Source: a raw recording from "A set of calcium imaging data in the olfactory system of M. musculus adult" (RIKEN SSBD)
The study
In vivo two-photon GCaMP imaging of the adult mouse olfactory system, covering sensory neurons in the epithelium, their axon terminals in the bulb, and mitral/tufted (M/T) cell dendrites and cell bodies. The collection compares activity during nasal airflow and during odors at several dilutions.

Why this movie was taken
It is one trial (field posterior3, trial 4, airflow rate 100, probably mL/min) of a series repeating airflow at rates including 50, 100, 200 and 300 in the same field. It shows M/T dendrites in olfactory bulb glomeruli; the GCaMP variant is not recorded. Both panels show the same 509 x 509 µm field, 1.99 µm per pixel. Left: fluorescence in gray, lightly smoothed. Right: dF/F against the mean of 0-9 s, 4 µm blur: black no change, red +30%, yellow +80%, white +150% or more, blue -25%, cyan -50%. 104 frames, 0.429 s apart, 3-frame running mean, 0.0 to 44.2 s. Stimulus times are not recorded; onset near 13 s is only inferred from sampled trials of the series, and the end is unknown. No motion or bleaching correction; single sniffs are not resolved, and fast flicker or banding may be aliasing.

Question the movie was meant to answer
Does M/T dendrite calcium change during nasal airflow at this rate, and if so where, when and in which direction?

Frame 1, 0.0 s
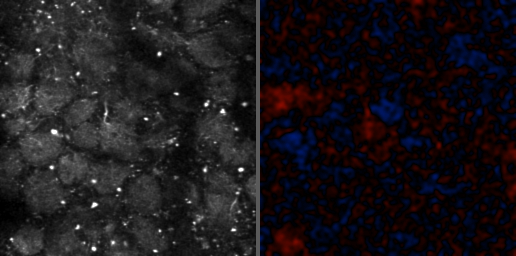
The mouse's olfactory bulb is at rest, presumably before airflow, but its output neurons are not silent. The rounded territories, mostly 60-90 µm across and packed side by side, are glomeruli filled with GCaMP-labelled mitral/tufted dendritic tufts. The darker gaps between them probably hold periglomerular cells, glia and vessels. In each glomerulus, axons of sensory neurons expressing one odorant receptor release glutamate onto the tufts, while local interneurons limit their firing, so GCaMP brightness follows the balance of excitation and inhibition in each channel.

Many olfactory sensory neurons are known to respond to mechanical force as well as odor, and airflow alone excites about half of glomeruli in other rodent work [PMC13116878], so airflow could drive some glomeruli here and, through interneurons, suppress others. This trial tests that at one flow rate.

Already, calcium differs from its 0-9 s mean in glomerulus-sized patches: a few tufts are slightly high, by roughly 5-10%, and neighbors slightly low (all percentages include detector offset, so true changes are larger). A bright, thin process, probably a primary dendrite, is raised together with the tuft it meets, as expected if both belong to the same neurons. This patchwork probably reflects spontaneous or breathing-related input, with each glomerulus fluctuating separately. The finer speckle elsewhere is at noise level, and the compact bright puncta show no matching change.

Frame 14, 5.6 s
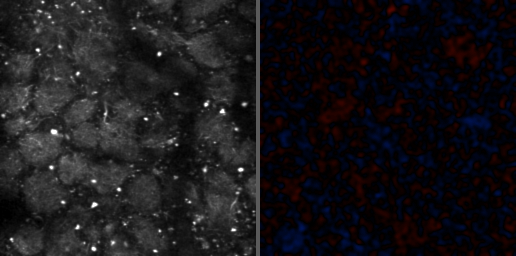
The bulb is still in its resting state, and its glomeruli keep fluctuating one by one without settling on a new level. The tuft in the lower-left corner is high for the first second, low at 1.7 s, high again at 2.6 s and slightly low now. The left-edge tuft that began high dips by 3.9 s, while the large one beside it starts low and returns to its mean. The central tuft joined by the bright process rises a second time at 2.6 s.

Each change fills much of one glomerulus while neighbors stay flat or go the other way, which argues against brain movement or shifting focus. Sister M/T cells are known to share sensory input and be coupled within the glomerulus, probably why a tuft moves as a unit. Breathing-driven input or intrinsic bursting could cause this; sampling is too slow to tell. By now most tufts are close to their mean, so any airflow response must outlast or exceed these swings of roughly 5-12%.

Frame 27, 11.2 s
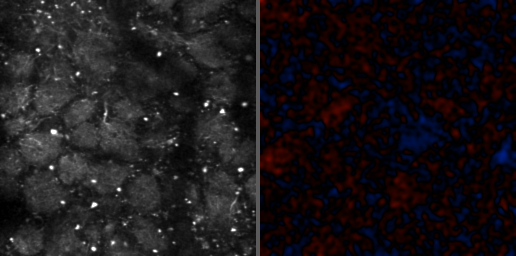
The bulb is still in its spontaneous state, probably still before airflow; single glomeruli swing no harder than before, but several now hold a deviation for longer. M/T dendrites in the large left tuft gain calcium from about 6 s, peak at about 10% above baseline at 6.9 s and again at 8.6 s, and partly fall back by 9.4 s. By 11.2 s the raised signal lies mainly along the left edge. The tuft above them stays low from about 7 to 10 s, then recovers, and the right-edge tuft goes from high at 7.3 s to low from 9.4 s on.

In the center, a small tuft is high while the one above it is low at 9.4 s; by 11.2 s the upper one is high and the small one near its mean. Lateral inhibition through periglomerular or short-axon cells could produce such opposition, but independent input, or breathing aliased by slow sampling, fits too.

My earlier test needs tightening: single tufts hold deviations of 5-10% for 3-5 s unaided, as the lower-left corner tuft did below its mean from 4.3 to 9.4 s. Duration alone is therefore weak evidence, and an airflow response should be coordinated across glomeruli or clearly larger.

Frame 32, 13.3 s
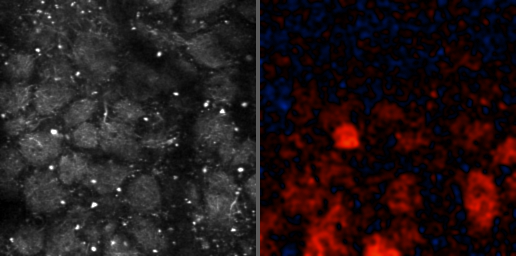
The bulb now leaves its spontaneous pattern: between 12.9 and 13.3 s, M/T dendrites in many glomeruli gain calcium together, meeting the coordination test. Just before, glomeruli still drifted separately: the large left tuft went from high at 12.0 s to low at 12.9 s, and a broad tuft below center dipped from 12.4 s. Then the small central tuft jumps to nearly 30% above baseline, with rises of about 10-25% in the lower-right tuft, the right-edge tuft that had been low, and several along the bottom.

This fits airflow onset, with sensory axons probably releasing glutamate in many channels at once. Mechanosensitivity or trace odor in the air line could supply the drive. A chance deep sniff is less likely, because repeat trials of this field begin to rise in the same frame. Unequal rises suggest channels differ in input or inhibition. Stable puncta argue against movement. The upper field is still flat or slightly low, but onset partway through a line-by-line scan could mimic this, so the regional difference needs later frames.

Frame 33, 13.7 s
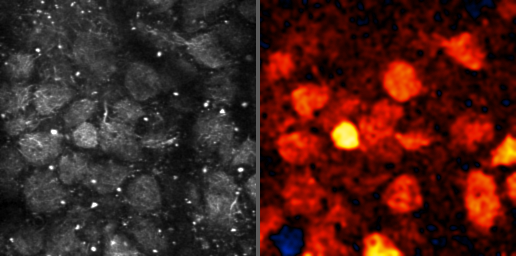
The bulb's response now spreads across the whole field and divides by sign: M/T dendrites in most glomeruli gain calcium while one lower-left tuft begins to lose it. The small central tuft roughly doubles its baseline fluorescence, the right-edge and bottom-center tufts reach about 60-70%, and many others sit near 25-40%, well beyond the 5-12% spontaneous swings. The upper tufts, flat a frame ago, have joined at comparable strength. Their delay was probably scan timing plus the running mean, since the same top-to-bottom gradient appears at onset in repeat trials.

Strong and weak tufts lie side by side with sharp glomerular borders, as expected if each receptor channel receives its own drive. The fainter rise between them may be neuropil or out-of-focus light. The lower-left tuft drops about 7% from near baseline, while the tissue beside it is still rising slightly. Inhibition through periglomerular or short-axon cells could outweigh weak sensory input there, but this tuft also dipped as far spontaneously, so its fall must deepen to count.

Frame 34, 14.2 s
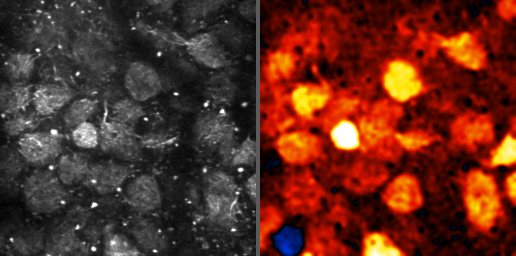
The airflow response is still building, and the glomeruli are separating by strength rather than rising equally. M/T dendrites in the small central tuft reach about 150% above baseline or more and now stand out in raw fluorescence. The upper-central and upper-left tufts climb from roughly 40% to 75-85%, and the right-edge tuft passes 100%, while the large lower-left tuft gains little and stays near 20-25%. Such differences suggest unequal sensory drive or local inhibition, though indicator level and saturation also shape the size of the signal. The running mean stretches a sudden onset over about three frames, so the true rise may be steeper.

A thin process leaving the upper-left tuft brightens with it. It is probably a primary dendrite, suggesting that calcium also rises outside the tuft, as expected if the M/T cells are spiking.

The suppressed tuft deepens to about 13% below baseline across its whole profile while its neighbors stay raised. That is just beyond its deepest spontaneous dip of about 9%, which strengthens the case for glomerulus-specific inhibition.

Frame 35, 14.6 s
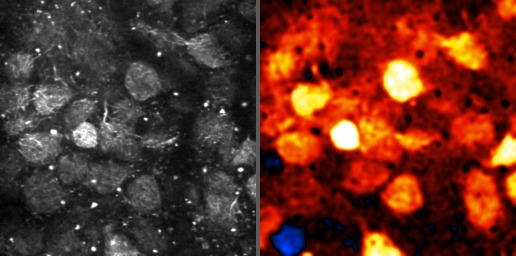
The airflow response reaches its field-wide peak and the glomeruli diverge: some channels keep gaining M/T calcium while others already fall back. The upper-central tuft climbs from about 85% to 130% above baseline, the upper-left tuft from about 75% to 95%, and the small central tuft stays beyond 150% while its raw fluorescence still rises. Meanwhile the large lower-left tuft drops from about 23% to 15%, the lower-right tuft weakens, and the tissue between the lower tufts returns to baseline or slightly below.

Line-by-line scan timing alone cannot explain this, because the round lower-central tuft, at the same level as those that fade, still edges up. Recruited inhibition may be trimming weaker channels, but a brief sensory input or breathing phase could also end their rise.

The suppressed tuft deepens to about -17%, nearly twice its deepest spontaneous dip, after roughly a second. Its size now sets it apart more clearly than its duration.

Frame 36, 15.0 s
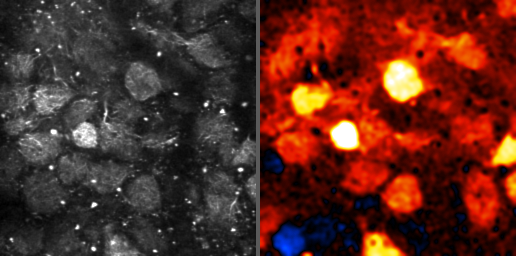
The bulb's response is narrowing to fewer channels: M/T dendrites in moderately driven glomeruli lose calcium quickly while the strongest lose it slowly. The upper-right tuft falls from roughly 65% to 40% above baseline, and the left tuft and the broad tuft beside the small central one lose about a third of their rise. The right-edge tuft drops from about 135% to 110%, the upper-left one slips only slightly, and the upper-central tuft barely changes. The small central tuft is beyond the display range, but its raw fluorescence has begun to dim. A common end of input followed by indicator decay should lower them all by similar fractions, which they do not do.

Strength alone does not decide which tufts last, since the round lower-central tuft loses only about a fifth of its moderate rise. Channels probably differ in how long their sensory input lasts, how it adapts, or how strongly interneurons limit it.

Below-baseline signal also spreads weakly: tissue beside the suppressed lower-left tuft slips a few percent low, as does a small left-edge patch. Growing inhibition would fit, but so would withdrawal of ongoing input; dips this small cannot be separated from spontaneous ones.

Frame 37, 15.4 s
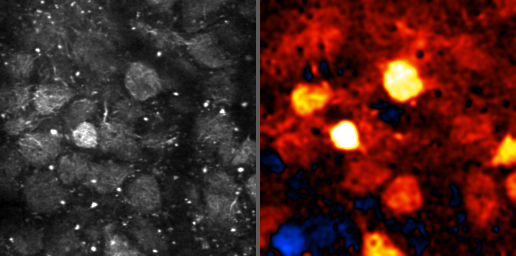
M/T calcium keeps draining from weaker and moderate channels, leaving activity concentrated in a few glomeruli. The upper-right tuft roughly halves again, to about 20% above baseline, and the left and lower-right tufts fade too. The decline now reaches stronger channels: the upper-left tuft slips from about 85% to 65%, the right-edge tuft from about 110% to 80%, and the bottom-center tuft from about 77% to 60%. The upper-central tuft stays near 120%.

Since calcium and indicator can clear this fast in the upper-right tuft, the upper-central tuft probably still receives input rather than just decaying slowly. The small central tuft remains beyond the display range, but its raw fluorescence keeps dimming gently, so it too is past its peak.

The suppressed lower-left tuft holds near -18%. A weak new dip also appears just below the upper-central tuft. Surround inhibition from that active glomerulus could explain it, but the loss of diffuse neuropil signal might uncover a similar dip. The lower-left tuft has been low for under two seconds, but about twice as deeply as in any spontaneous dip.

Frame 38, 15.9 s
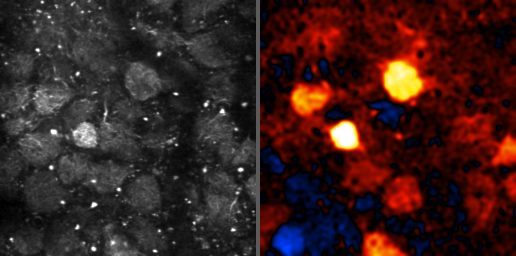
The airflow response is now fading even in the best-driven channels, while more tissue slips below baseline. The upper-central tuft, the strongest holdout within display range, starts to lose M/T calcium clearly, falling to roughly 105%. The right-edge tuft drops from about 80% to 45%, and the upper-left and bottom-center tufts sink more gently. The small central tuft is still off the display scale, but its decline in raw fluorescence steepens. Shared decline fits waning sensory drive, through adaptation or airflow ending, with indicator decay slowing the visible fall.

The dip below the upper-central tuft grows, and a weak new one appears in part of the faint glomerulus just above the small central tuft. Both adjoin strongly active channels, but lateral inhibition in the bulb is known to come from scattered rather than neatly surrounding glomeruli [PMC6367436], so adjacency alone proves little. Weak dips also appear farther off, in the large tuft above the suppressed lower-left one, so a broader loss of excitation could contribute. The suppressed tuft holds near -20%, about twice its deepest spontaneous dip.

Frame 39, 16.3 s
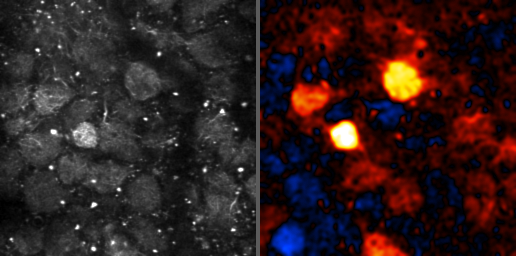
The airflow response keeps waning, and below-baseline calcium now reaches glomeruli that were excited moments ago. M/T dendrites in the left tuft, which rose at onset, slip marginally below baseline in patches, and the upper-left-edge tuft, more than 60% above baseline at the peak, is now about 8% below. Indicator decay alone would only return them to baseline, so a net loss of excitation is likely, through delayed inhibition or reduced ongoing input, though dips this small could each be spontaneous.

The dip above the small central tuft grows to fill more of that faint glomerulus, still consistent with inhibition from its active neighbor. But the dips along the upper left edge and scattered weakly at far upper right are less easily tied to one active neighbor, favoring some broader withdrawal of drive.

The upper-central tuft eases to around 90% above baseline, the upper-left, right-edge and bottom-center tufts fall faster, and the small central tuft's off-scale core shrinks again. The suppressed lower-left tuft stays near -20%, twice its deepest spontaneous dip and steadier than its earlier fluctuations.

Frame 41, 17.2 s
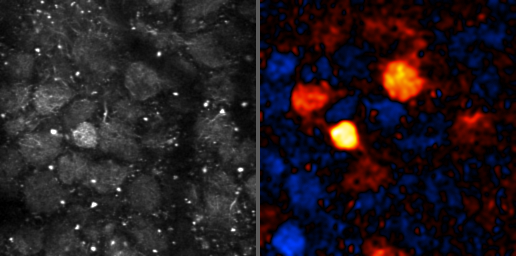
The bulb's airflow response is collapsing to a few glomeruli, and suppression now outlasts it in many others. M/T calcium in the right-edge tuft falls almost to baseline by 16.7 s, and the round lower-central tuft, which had held a moderate rise, reaches baseline or slightly below by 17.2 s. Drops this fast suggest their excitation ended or was actively cut off. The upper-central tuft declines to about 60%, the upper-left more slowly, and the small central tuft finally returns within display range, still above 100%.

The lower-left tuft has stayed near -20% for some 2 s without its usual fluctuation, so airflow-linked suppression is credible, and the same tuft falls at the same moment in repeat trials of this field. Dips of about 7-12% also fill the upper-left-edge glomerulus and those beside the active central channels, with weaker ones in the upper right. Their glomerular outlines argue against bleaching alone. Inhibition from neighbors fits the central dips, but such widespread loss suggests broader interneuron recruitment or less ongoing sensory input as well.

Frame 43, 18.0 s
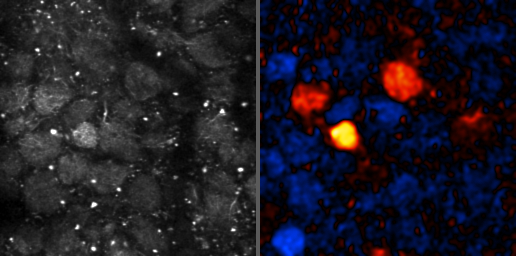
The airflow response is now mostly a slow decay in three glomeruli, while below-baseline calcium broadens around them. M/T dendrites in the upper-central tuft fall from about 60% to 37% above baseline, the small central tuft slips to roughly 90%, and the upper-left tuft loses least, holding near 30%. All three fall more slowly than the upper-right tuft did earlier, so residual sensory input or prolonged M/T firing probably still supports them, although strongly loaded indicator may also clear slowly.

The weak rise below and to the right of the small central tuft nearly disappears, as does the diffuse signal across the upper field. The left tuft, excited at onset, now dips by nearly 10% through much of its area. The lower-left tuft stays near -20% after more than 4 s below baseline, strengthening the case for airflow-linked suppression. The faintest new dips cross glomerular borders, so lost out-of-focus signal could add to inhibition or reduced drive there.

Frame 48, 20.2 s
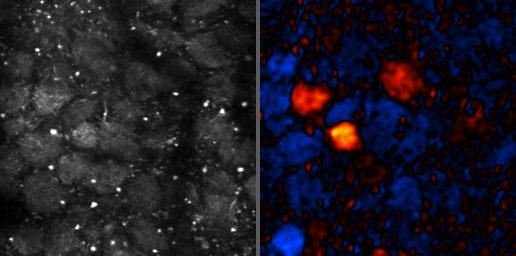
The three surviving glomeruli now decay on separate schedules. M/T dendrites in the small central tuft hold near 85% above baseline until about 18.9 s, then fall to roughly 57% by 20.2 s. The upper-central tuft declines steadily from about 37% to 20%, while the upper-left one dips to 22% and climbs back to about 30%, now the higher of the two. Passive indicator clearance should not leave a plateau or a rise, so both the small central and upper-left channels probably still receive sensory input or sustain their own firing.

The lower-left tuft remains near -22%, more than twice its deepest spontaneous dip and with little fluctuation, so suppression linked to the airflow response is well supported, and repeat trials show it at the same depth. The dip below the upper-central tuft becomes only marginally shallower, and the one above the small central tuft does not ease. Surround inhibition from those active tufts is an unlikely sole cause: in a trial at rate 300 both stay far brighter at this time, yet the adjoining dips are weaker or absent. Reduced ongoing drive or slower inhibition may maintain them. A rise of a few percent below and to the right of the small central tuft is no larger than spontaneous activity.

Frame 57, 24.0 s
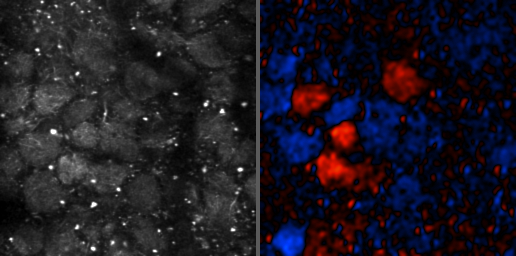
The bulb enters a second, later phase: one glomerulus that hardly joined the airflow excitation now switches on. M/T dendrites in the tuft just below the small central one, near baseline until about 23.2 s, rise to roughly 30% above it by 24.0 s and brighten in raw fluorescence, while their right-hand neighbor gains under 10%. Alone this would pass for a spontaneous burst, but the same tuft switches on within about half a second of this time in five other trials of the field, at rates 50, 100 and 300, and at 300 the still-excited tufts collapse at this moment. A response to airflow ending near 23 s is therefore likeliest, though no stimulus mark confirms it. Offset responses are known in juxtaglomerular neurons [PMC3578271]; release from inhibition or a change in sensory input could drive this one.

The small central tuft climbs back slightly, to about 67% at 21.0 s, then falls to under 30%. The upper-left tuft halves to roughly 15% and levels off, and the upper-central tuft eases from 20% to 16%.

The lower-left tuft remains near -20% after 10 s. The dip above the small central tuft also persists as that tuft weakens, so ongoing surround inhibition from it is unlikely to be the sole cause.

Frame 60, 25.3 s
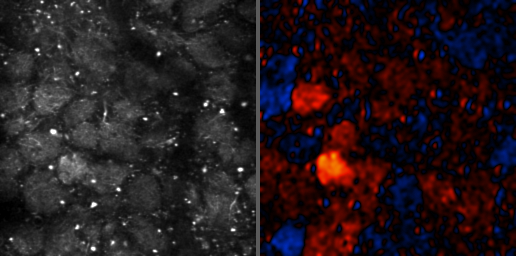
The bulb now combines a strong burst in one glomerulus with a weak, widespread recovery of M/T calcium. Dendrites in the tuft below the small central one climb from about 30% to 45% above baseline by 24.9 s, then hold, while its right-hand neighbor stays weakly raised. Faint gains spread through the upper field, the left edge and the lower right, lifting the field average from slightly below baseline to slightly above. The same recovery follows the burst in repeat trials, so it is probably tied to the end of airflow rather than to chance breathing or a focus change, though part of the diffuse gain may be neuropil.

The upper-central tuft sinks from roughly 16% to 7% and the small central tuft to about 15%, while the upper-left rises to about 23%, so a uniform signal shift cannot account for everything.

Dips above and left of the small central tuft largely clear, and the one below the upper-central tuft swings from 9% below to 8% above baseline, despite the strong burst nearby. Slow release from inhibition or returning input would fit. The lower-left tuft starts to recover, from about -20% to -13%, while the upper-left-edge and round lower-central tufts remain slightly low, so recovery is staggered between glomeruli.

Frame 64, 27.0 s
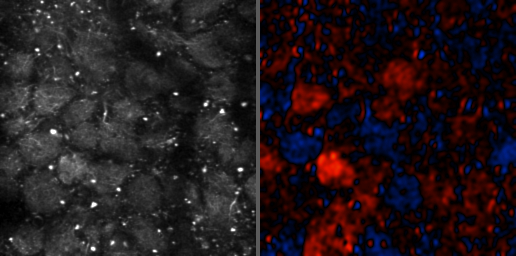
The airflow-linked suppression is now lifting in its clearest example: M/T dendrites in the lower-left tuft climb from about -13% almost to baseline by 27.0 s, after some 13 s below it. The upper-left-edge tuft recovers too, to slightly above baseline, its upper part first. This reversal argues against bleaching and fits inhibition ending or baseline sensory drive returning as airflow stops. The lower-left tuft recovers within about a second of this time in repeat trials of the field, which supports a stimulus-locked offset even without a stimulus mark.

Recovery is not uniform. The left tuft slips back to roughly -8%, the broad tuft right of the small central one dips, and, weakly, so does the glomerulus above it. Meanwhile the burst fades from about 47% to 30%, the small central tuft reaches baseline, and gains of about 10% appear in the upper-central tuft, the bottom tuft and the small left-edge patch, which had been suppressed. Opposite changes side by side suggest independent inputs or local inhibition again shape single glomeruli. Paired opposite-sign edges on the bright process and puncta reveal slight sideways movement, about 1 µm, too small to explain whole-tuft changes.

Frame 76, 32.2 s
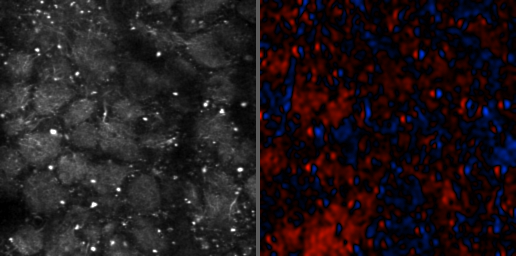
The bulb is settling back toward its pre-airflow state, but several glomeruli that were suppressed during the response first rebound above baseline. M/T dendrites in the tuft below the upper-central one, 10-14% low for much of the response, reach nearly 20% above baseline at 28.3 s and then fade. The lower-left tuft overshoots to about 15% at 28.3 s and stays roughly 10% high at 32.2 s, and the small left-edge patch is raised by a similar amount. Release from sustained inhibition, or rebound firing after it, would fit.

The bursting tuft stays around 25-30% above baseline until about 29.2 s, briefly joined by the right-hand neighbor, then falls nearly to baseline in roughly two seconds, probably as input or intrinsic firing stops. The upper-left tuft fades to about 10%.

The left tuft's small dip clears by 28.8 s, and the round lower-central tuft recovers more gradually. The long-suppressed glomerulus above the small central tuft now sits weakly above baseline, while the small central tuft itself, the strongest airflow responder, slips slightly below.

A bottom tuft holds near +15% and the right-edge tuft near -7%. The bottom tuft's late gain recurs in other trials at rates 50 and 100, so it is probably a late airflow effect.

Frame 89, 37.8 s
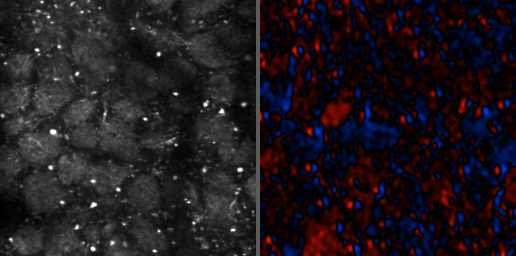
The bulb stays mostly in its spontaneous regime, with single glomeruli rising and falling by about 5-15% and no second airflow-like response. A weak gain shared by many tufts near 33.9 s gives way to a few scattered dips by 36.0 s. Breathing-linked drive could cause this, but so could a slight focus change. M/T dendrites in the upper-left-edge tuft reach about 20% at 33.9 s, ease, and rise again at 36.0 s; a tuft at lower right is up by under 10% from 33.0 to about 35 s, then fades. The lower-left tuft, suppressed during the response, holds its rebound near 15% until about 35 s, then returns to baseline by 38 s.

The glomerulus above the small central tuft, also suppressed after airflow onset, flickers up to about 13% above baseline and fills again to 12% by 37.8 s. The broad tuft right of the small central one, weakly raised until 36.0 s, now dips slightly, consistent with local inhibition or independent input.

The bottom tuft eases to a smaller raised core near 9%, while the right-edge dip clears around 34.3-35.2 s and returns. Such slow swings make duration alone weak evidence for airflow suppression; the lower-left tuft's depth and its onset with the response matter more.

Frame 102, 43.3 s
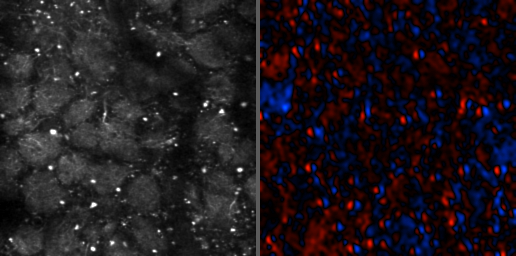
The bulb remains in its spontaneous regime, with glomeruli switching one at a time and nothing resembling the coordinated rise at 13 s. M/T dendrites in the glomerulus above the small central tuft stay about 12% above baseline until 38.6 s, return to near baseline by 39.5 s, rise again to 15% at 41.6 s and fade by 43.3 s. Two episodes about 3-4 s apart suggest intermittent bursting or slow modulation of input, though sparse sampling of breathing could produce the same rhythm.

The left tuft below it sinks gradually from about 38 s to roughly 10% below baseline at 40.3-41.6 s, then recovers. Its dip begins while the bursting glomerulus is still raised and deepens after that one falls quiet, so the timing neither supports nor excludes inhibition from that neighbor. The left-edge and right-edge tufts stay low while the bottom tuft fades, so slow deviations remain common.

The strongest airflow responders now sit near baseline: their large excitation was transient. The weaker suppression after it, about 10-14% in many glomeruli, was only slightly deeper than ongoing fluctuations, so single-trial size alone would not establish it; its recurrence in the same glomeruli in repeat trials does more. What drives it is not reported here.

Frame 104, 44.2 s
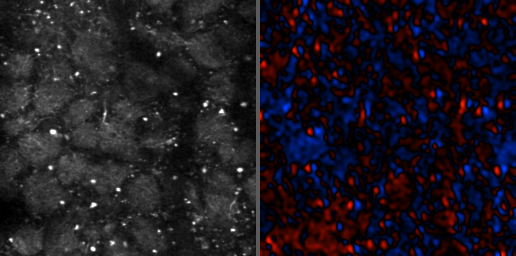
The bulb ends the trial in its spontaneous regime, with glomeruli still changing one at a time. M/T dendrites in a left tuft lose calcium, from near baseline at 43.3 s to roughly 10% below it at 44.2 s, across most of the glomerulus. Meanwhile the long-low left-edge tuft partly recovers, and the tufts along the lower-left border stay weakly raised by about 5-10%. The right-edge tuft stays low. Independent sensory input or shifting local inhibition could explain these opposite changes. Paired edges on puncta show residual sideways displacement, which would not produce a whole-tuft dip. The field average is back at its starting level, so bleaching is slight.

For this trial, M/T calcium did change: a brief, widespread excitation began near 13 s, was strongest in a few glomeruli, and was followed by weaker, glomerulus-specific suppression, then by a late burst and rebound from about 23.5 s. The timing fits the inferred airflow onset and an airflow end near 23 s. Repeat trials of this field show the same sequence in the same glomeruli, which makes a chance deep sniff or spontaneous activity unlikely. Mechanosensory drive and trace odor in the air line still cannot be separated.

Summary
In the olfactory bulb, each glomerulus collects axons of sensory neurons sharing one receptor type. M/T dendritic tufts there combine this input with local inhibition, and GCaMP reports the resulting calcium. From 0 to 12.9 s, single glomeruli fluctuated separately by about 5-12%, some for 3-5 s. At 12.9-13.3 s many tufts gained calcium together, and by 14.6 s most of the field was raised, with the small central tuft above 150%. Weaker channels began falling by 14.6 s. By 17-18 s activity was concentrated in three decaying glomeruli, while several others, including some excited at onset, had dropped about 10-14% below baseline. The lower-left tuft fell at onset without a clear rise and stayed near -20% until about 24.5 s. The tuft below the small central one switched on at about 23.6 s, reached nearly 50% and faded by about 31 s, while suppression lifted and some suppressed tufts rebounded 15-20% above baseline near 28 s. Separate fluctuations then dominated until 44.2 s.

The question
Largely answered. M/T dendrite calcium clearly changed: a coordinated increase began near 13 s, peaked around 14.6 s and was strongest in the small central, right-edge, upper-central, upper-left and bottom-center tufts. Suppression was weaker and glomerulus-specific, beginning at 13.7 s in the lower-left tuft and spreading later (16.3 s, with some remaining at 25.3 s). Size, synchrony and sharp glomerular borders separate the excitation from the activity before 12.9 s. Three repeats at this rate show the same onset, the same excited and suppressed glomeruli and the same late burst, so the response is locked to the trial; one trial each at 50 and 300 agrees at onset. At 50 the peak was similar, whereas at 300 the strongest tufts stayed excited until about 23.5 s, which suggests airflow lasted about 10 s and that rate changes persistence more than the first peak. Without stimulus marks, a sniff record or an odor-free control, timing stays inferred, and mechanosensation cannot be separated from trace odor.

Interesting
1. Some glomeruli reversed sign: the upper-left-edge tuft was more than 60% up at 14.6 s but below baseline from 16.3 to 25.3 s, whereas the lower-left tuft was suppressed from the start. The first kind of dip was nearly absent in a 300 trial although the active neighbors were brighter, which argues against simple surround inhibition and for reduced ongoing drive or a rate-dependent balance. Confidence is moderate. Test with simultaneous axon-terminal imaging and GABA receptor blockade across rates.

2. The strongest responders decayed unevenly, with plateaus: the small central tuft held near 85% until 18.9 s, then near 60% from 19.7 to 21.9 s. This suggests continuing input or self-sustained M/T firing rather than passive clearance. Repeats decayed over similar times but without identical steps. Confidence is moderate. Test with faster imaging, recorded respiration and glutamate imaging to separate input from output.

3. The tuft below the strongest responder burst at 23.6-25.3 s with little preceding airflow response, just before suppression lifted elsewhere. It did so in all six trials compared, so chance is unlikely and an off-response or release from inhibition is favored. Confidence is high for stimulus locking and low for mechanism. Test whether it follows airflow offset across different durations, including no-flow trials.

